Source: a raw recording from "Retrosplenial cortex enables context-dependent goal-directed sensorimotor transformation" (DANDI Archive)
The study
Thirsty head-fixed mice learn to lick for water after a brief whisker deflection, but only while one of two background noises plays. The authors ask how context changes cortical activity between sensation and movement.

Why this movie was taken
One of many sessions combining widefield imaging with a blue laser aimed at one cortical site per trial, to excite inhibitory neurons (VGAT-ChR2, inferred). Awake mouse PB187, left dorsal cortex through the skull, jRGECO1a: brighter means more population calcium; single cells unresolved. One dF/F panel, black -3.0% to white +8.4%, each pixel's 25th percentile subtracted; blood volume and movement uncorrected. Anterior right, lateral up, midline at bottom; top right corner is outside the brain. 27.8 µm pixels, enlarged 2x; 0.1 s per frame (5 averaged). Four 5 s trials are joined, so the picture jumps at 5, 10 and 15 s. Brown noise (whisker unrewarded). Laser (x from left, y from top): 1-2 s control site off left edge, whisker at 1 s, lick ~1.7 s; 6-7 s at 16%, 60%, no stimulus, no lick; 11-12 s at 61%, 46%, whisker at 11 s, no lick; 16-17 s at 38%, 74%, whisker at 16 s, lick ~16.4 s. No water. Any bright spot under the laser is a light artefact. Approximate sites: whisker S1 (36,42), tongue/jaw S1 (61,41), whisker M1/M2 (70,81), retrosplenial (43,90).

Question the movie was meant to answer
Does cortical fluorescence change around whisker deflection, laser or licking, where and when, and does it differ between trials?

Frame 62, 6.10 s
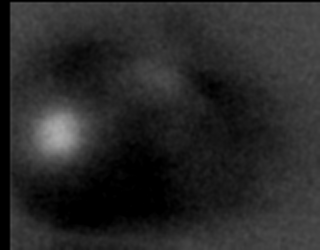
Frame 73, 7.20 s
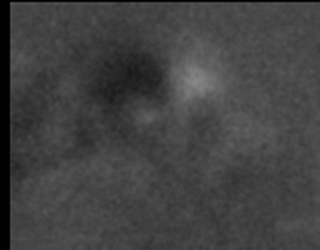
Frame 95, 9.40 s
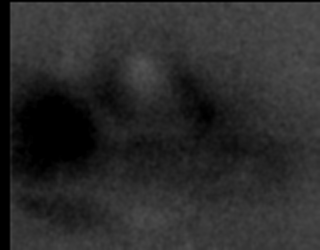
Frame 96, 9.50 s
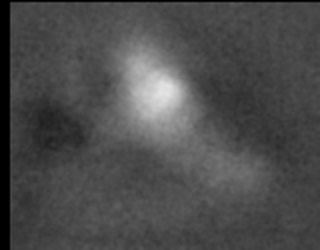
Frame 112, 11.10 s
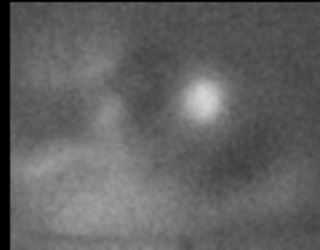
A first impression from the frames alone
A laser-free low state replays the pattern made by the laser, including a face S1 burst 0.1 s later. Seen: at 6.1 s (laser) posterior cortex is deeply quiet, lateral frontal cortex is dim and a weak face S1 island remains; at 6.2 s that island brightens strongly. At 9.4 s, over 2 s after the laser, almost the same layout appears, and face S1 bursts at 9.5 s. The spatial match and the 0.1 s step to a face burst are not explained. Guess: the laser may push cortex into one of its own low states, in which face S1 is spared or released, rather than imposing a new pattern.

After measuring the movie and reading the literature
Face-cortex flashes, not a replayed laser pattern
Two seconds after a laser pulse a mouse's cortex dipped and its face area flashed, but the dip only loosely resembles the laser's pattern, and similar flashes occur before the laser and in other trials without a laser on the brain.

Tests first. A causal replay needs repeated laser trials at this site; there is one, so it cannot be tested. The first reader's template search could be run, and came out against the idea: the best laser-free two-frame match does not beat a time shuffle in the main movie (p=0.09) or in 0 of 5 others.

The two moments themselves are real. Cortex is low at 6.1 s under the laser and at 9.4 s without it, and face S1 brightens one frame later, by 2.6% and 6.8%. But the low maps correlate at only 0.39 outside the laser spot, and two other laser-free frames match better. Medial posterior, auditory and retrosplenial cortex are near their lowest at 6.1 s but not at 9.4 s, when the darkest place is one the light artefact hid at 6.1 s. What is shared, a face island and a dark lateral frontal band, was present before the laser, with face steps at 5.6 and 5.9 s.

My reading is an ongoing fluctuation of this trial. Its apparent 2-5 Hz face power is more than tenfold that of the other three trials, and another no-lick trial of the same mouse shows more, with a 6.4% flash at 12.9 s after an off-brain beam had ended. Calling it quiet wakefulness is inference. Across 16 jRGECO1a trials, 8 of 10 no-lick trials exceed every lick trial in whole-trial power, but away from laser and stimulus only 4 of 10 do (p=0.053).

Do flashes follow lows? Large steps are commoner after low frames, but low activity over the rest of cortex adds no upward push once the face's own level is included, in 5 of 5 jRGECO1a movies. Against a pure return to the mean, 13 of 29 large face steps follow a lateral frontal low, compared with 64 of 400 frames matched for face level. This may be a real link or a few lively trials; I did not separate them. Frames resembling 6.1 s far better than 9.4 s does are followed by a falling face signal.

The laser map has its own caution. Posterior cortex falls at laser onset in 4 of 4 no-stimulus trials with the beam off the brain, clearly in 2, and in 0 of 2 tdTomato trials. Seeing the flash, stray light or trial onset may contribute.

Averaging may alias faster rhythms, but joining did not create the sequence, and tdTomato lacks the flashes. The source paper reports widespread inhibition on average; spread and rebound of photoinhibition are known, as are spontaneous 5 Hz bouts in other areas. What remains is a modest description, not evidence of a replay.

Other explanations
1. Laser moves cortex into one of its own low states (first reader). For: 9.4 s is 3rd of 164 frames, its step 2nd; face steps follow frontal lows more often than matched frames (13/29 against 64/400). Against: r only 0.39; posterior mismatch; p=0.09 in the main movie and 0 of 5 others; one laser trial. About 8%.

2. Lasting laser effect or rebound. For: the former laser site is dark at 8.1-9.8 s for most frames; photoinhibition spreads and rebounds (PMC6892606). Against: the site had recovered to +2.1% at 7.9 s, then fell suddenly; posterior darkness occurs with an off-brain beam in rec_16214060. About 10%.

3. The 6.1 s low is partly a response to the light flash, stray light or trial onset. For: the medial posterior ROI falls in 4 of 4 no-stimulus off-brain-laser jRGECO1a trials (-0.9 to -3.3%) and rises 0.3-0.4% in 2 of 2 no-stimulus tdTomato trials; one off-brain map correlates 0.73 with 6.1 s. Against: only 2 of 4 are below all same-trial comparison times, and other off-brain maps correlate 0.24-0.48. Can coexist with the main explanation; about 25% that it contributes.

4. Blood, movement or display. For: no correction; 8% of pixels clipped black at 6.1 and 9.4 s, 3% being border. Against: 0 of 4 tdTomato trials has a face step above 0.8%. About 4%.

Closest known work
Nearest opened: PMC6892606 (by keyword): VGAT photoinhibition spreads beyond the light, rebound decays over hundreds of ms. Differs: electrophysiology, no laser-free look-alikes in the passages read.
PMC13313688 (by keyword): same data, averaged inhibition maps; no laser-free comparison found.
PMC12894671 (by keyword): spontaneous 5 Hz bouts in awake widefield voltage imaging; differs: detected in visual and retrosplenial cortex.
PMC6476345 (by keyword): synchronized states in quiet waking, about 4 Hz component; rat laminar recordings, no maps.
Not opened, abstracts only: PMC6510533, PMC10015011, PMC5174115 (ongoing widefield fluctuations and waves).
Left as new: at most a description of face S1 flashes after lateral frontal lows in this task, 13 of 29 steps; not established as a general rule.

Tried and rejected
Raw and mean-removed template maps. Low-low pair correlations. Step-after-low against circular shift: significant in 5 of 6 movies including tdTomato (0.09 against -0.02), so not specific. Regression on the face's own level. Better matches to 6.1 s than 9.4 s, 0.74 at 18.8 s in rec_16214060 and 0.73 at 15.0 s in rec_16214100, are followed by a fall in the face (-1.7, -2.5%).

Could processing have made it? Both moments lie inside one 5 s trial, so joining did not. Subtracting one fixed map per pixel cannot create frame-to-frame change, though it affects map correlations. Averaging 5 raw frames can alias faster rhythms. Clipping and the laser spot limit map comparison. ROIs and thresholds were chosen after seeing the movie; no correction for multiple tests.

